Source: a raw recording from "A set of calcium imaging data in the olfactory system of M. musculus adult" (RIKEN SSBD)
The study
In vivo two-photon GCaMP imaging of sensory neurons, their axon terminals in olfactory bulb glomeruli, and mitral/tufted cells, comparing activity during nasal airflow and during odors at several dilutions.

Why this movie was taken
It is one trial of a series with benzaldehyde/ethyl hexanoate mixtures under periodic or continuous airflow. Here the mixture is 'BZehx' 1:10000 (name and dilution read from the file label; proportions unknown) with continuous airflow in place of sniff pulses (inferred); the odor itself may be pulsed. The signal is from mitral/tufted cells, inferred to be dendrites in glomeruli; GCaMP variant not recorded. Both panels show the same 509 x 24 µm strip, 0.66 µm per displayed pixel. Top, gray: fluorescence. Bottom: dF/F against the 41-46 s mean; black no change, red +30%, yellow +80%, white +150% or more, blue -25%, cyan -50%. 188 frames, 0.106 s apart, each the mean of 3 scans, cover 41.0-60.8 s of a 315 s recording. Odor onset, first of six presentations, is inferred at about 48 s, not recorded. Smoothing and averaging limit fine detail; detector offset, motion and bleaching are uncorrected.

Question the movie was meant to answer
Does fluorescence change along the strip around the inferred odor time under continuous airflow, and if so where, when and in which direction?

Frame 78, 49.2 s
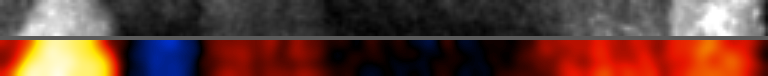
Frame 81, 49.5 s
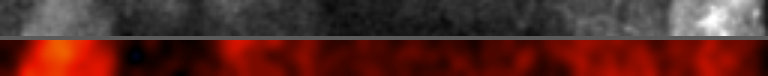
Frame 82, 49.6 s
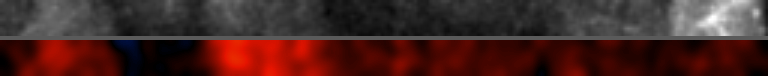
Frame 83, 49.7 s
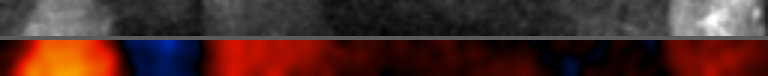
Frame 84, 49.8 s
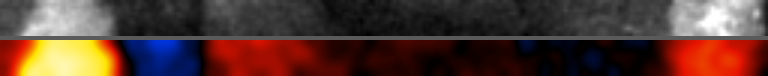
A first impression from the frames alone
One glomerulus peaks in the trough between its neighbours' bursts, then reverses sign. Seen: this domain reaches about 20% at 49.3 s, then its largest rise, about 25%, at 49.6 s when the far end, tuft and domain beside the tuft have nearly returned to rest. It is falling while the far end fires its second burst, and from 50.2 to about 51.9 s it is below baseline with even coverage and clear borders. Inference: its output is shifted by roughly half a cycle, as expected if inhibition from the strong glomeruli holds it down and releases it, or if its sensory input is simply slower. Downstream readers could separate such glomeruli by timing as well as strength.

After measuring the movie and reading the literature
A smell unit peaks between its neighbours' bursts
In two recordings of one patch of mouse olfactory bulb under steady airflow, one smell-processing unit reached its highest signal between two bursts of its neighbours, clearly in one recording and less securely in the other, and the cause could not be tested.

The cause of this timing could not be tested, and the recording in which it was first noticed is the weaker of two.

In the main movie the domain has two peaks, at 49.30 and 49.63 s, separated by a notch of about four quiet standard deviations. The far-end glomerulus and tuft burst at 49.22 and about 49.86 s. So the domain is high when its neighbours are low, as the first reader saw. But the claim that this is its largest rise does not hold firmly: 16% of quiet three-frame differences are as big as the difference between the peaks, and removing the glow seen in the adjacent dim zone at full strength makes the first peak the higher one and spreads the second into the next burst. The first peak is almost in phase with the neighbours, and the delay of the second is two thirds of a cycle, not half.

The second continuous-flow movie, _7, is stronger. The domain dips, peaks at 49.50 s between far-end bursts at 49.06 and 49.68 s, and the peak survives full background subtraction. The gap peak is therefore present in two of two continuous trials and robust in one. The dip after the first burst is beyond the quiet range; the dip after the second is not, and no clear rise follows it.

The drop below rest is clear in main (-16%) but inside the quiet range in _7, and the tuft shows it too. It looks like an ordinary after-response.

Under periodic airflow the same domain follows each artificial sniff, 0.12-0.13 s ahead of the far end with or without odor. Its amplitude barely changes while the suppressed glomerulus beside it loses most of its rhythm. This speaks against strong general inhibition of the domain, although airflow drive could mask weak inhibition. One outlying frame there, in the gap, may be a small odor response or slight timing jitter.

Late excitation plus a negative drive tied to the bursts is my preferred reading (about 50%), resting mostly on _7. Whether that drive is bulbar inhibition or a change in sensory input is unknown. The nearest paper opened, PMC8059884, shows that glutamate input already differs in timing and sign among glomeruli and that M/T calcium follows it. PMC6597857 argues for feed-forward inhibition. What is left as new is one glomerulus in two trials. The likely source paper was not readable and may plot these traces.

Averaging and smoothing cannot create a lag of three to four frames, but out-of-focus light can contribute in the main movie. Sensory-terminal imaging and the remaining presentations would decide.

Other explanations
1. Delayed or biphasic sensory input, about 40%. For: PMC8059884, M/T calcium closely mirrors diverse, sometimes suppressive or biphasic glutamate input. Against: airflow-driven timing is prompt (domain leads far end by 0.13 s in _8), though odor-driven timing may differ. Overlaps with the best explanation: the negative drive can itself be sensory.
2. Bulbar inhibition and release, about 25%. For: the first dip in _7. Against: rhythm spared in _8, no dip in main; strong airflow drive may mask weak inhibition.
3. Early and late components of different cells in one neuropil, about 15%. For: two peaks in main. Not resolvable.
4. In main, a broad response plus out-of-focus glow and noise, about 15% as a full account of main. For: a check. Against: notch survives subtraction; it does not explain _7.
5. Airflow change at the odor valve, about 5%; no flow trace.
Undershoot: ordinary after-response fall, shared by the tuft, plus slow drift (late mean -5%).

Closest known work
NEAREST: PMC8059884 (opened, passages). Same: glomerulus-specific latency, with suppression in 7.2% and biphasic responses in 3.5% of glomerulus-odor pairs, in glutamate input to M/T dendrites, mirrored in M/T calcium. Differs: inhalation-paced in the passages read; no gap-peaking glomerulus under continuous flow there.
PMC6597857 (opened, passages): artificial inhalation; M/T responses of diverse latency, multiphasic, some suppressed; argues for feed-forward inhibition.
PMC6367436 (opened, passages): lateral inhibition from few glomeruli, related to respiratory phase of the cell; unit recordings.
PMC5179112 (opened, one passage): respiration and evoked lateral inhibition interact.
PMC3610170 (opened, passages): M/T glomerular dynamics; no match seen.
PMC13116878 (opened, passages): cites Iwata 2017 on airflow responses.
PMC5890244 (abstract only): temporally diverse sister M/T cells.
LEFT AS NEW: at most this one glomerulus's gap peak under continuous flow, in two trials.

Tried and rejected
Rejected: duplicate frames and saturation; motion large enough to matter at the tuft side; sniff-paced rhythm in the domain before odor under continuous flow (15-21% of power at 1.4-1.9 Hz against 90% in _8).
Not rejected: background glow and noise as the reason f82 exceeds f79 in main.
Ambiguous: in _8 one domain frame (f82, in the far end's gap) is +24% above the sniff model, quiet maximum +13%; the next is -13%, quiet minimum -11%. This may be a hidden gap response or a shift of a steep rise (slope about 0.6 per frame) by under half a frame.
Processing: frames average 3 scans (0.106 s) and are smoothed, so lags of one frame are uncertain; lags of 3-4 frames are not created by this. The 4 um blur in the map cannot carry signal across an 70 um domain, and the gray panel agrees, but optical background can. Baseline choice affects the undershoot, not peak order. The excerpt holds only the first of six presentations.
Not possible: all-presentation cross-correlation, terminal imaging, GABA block.

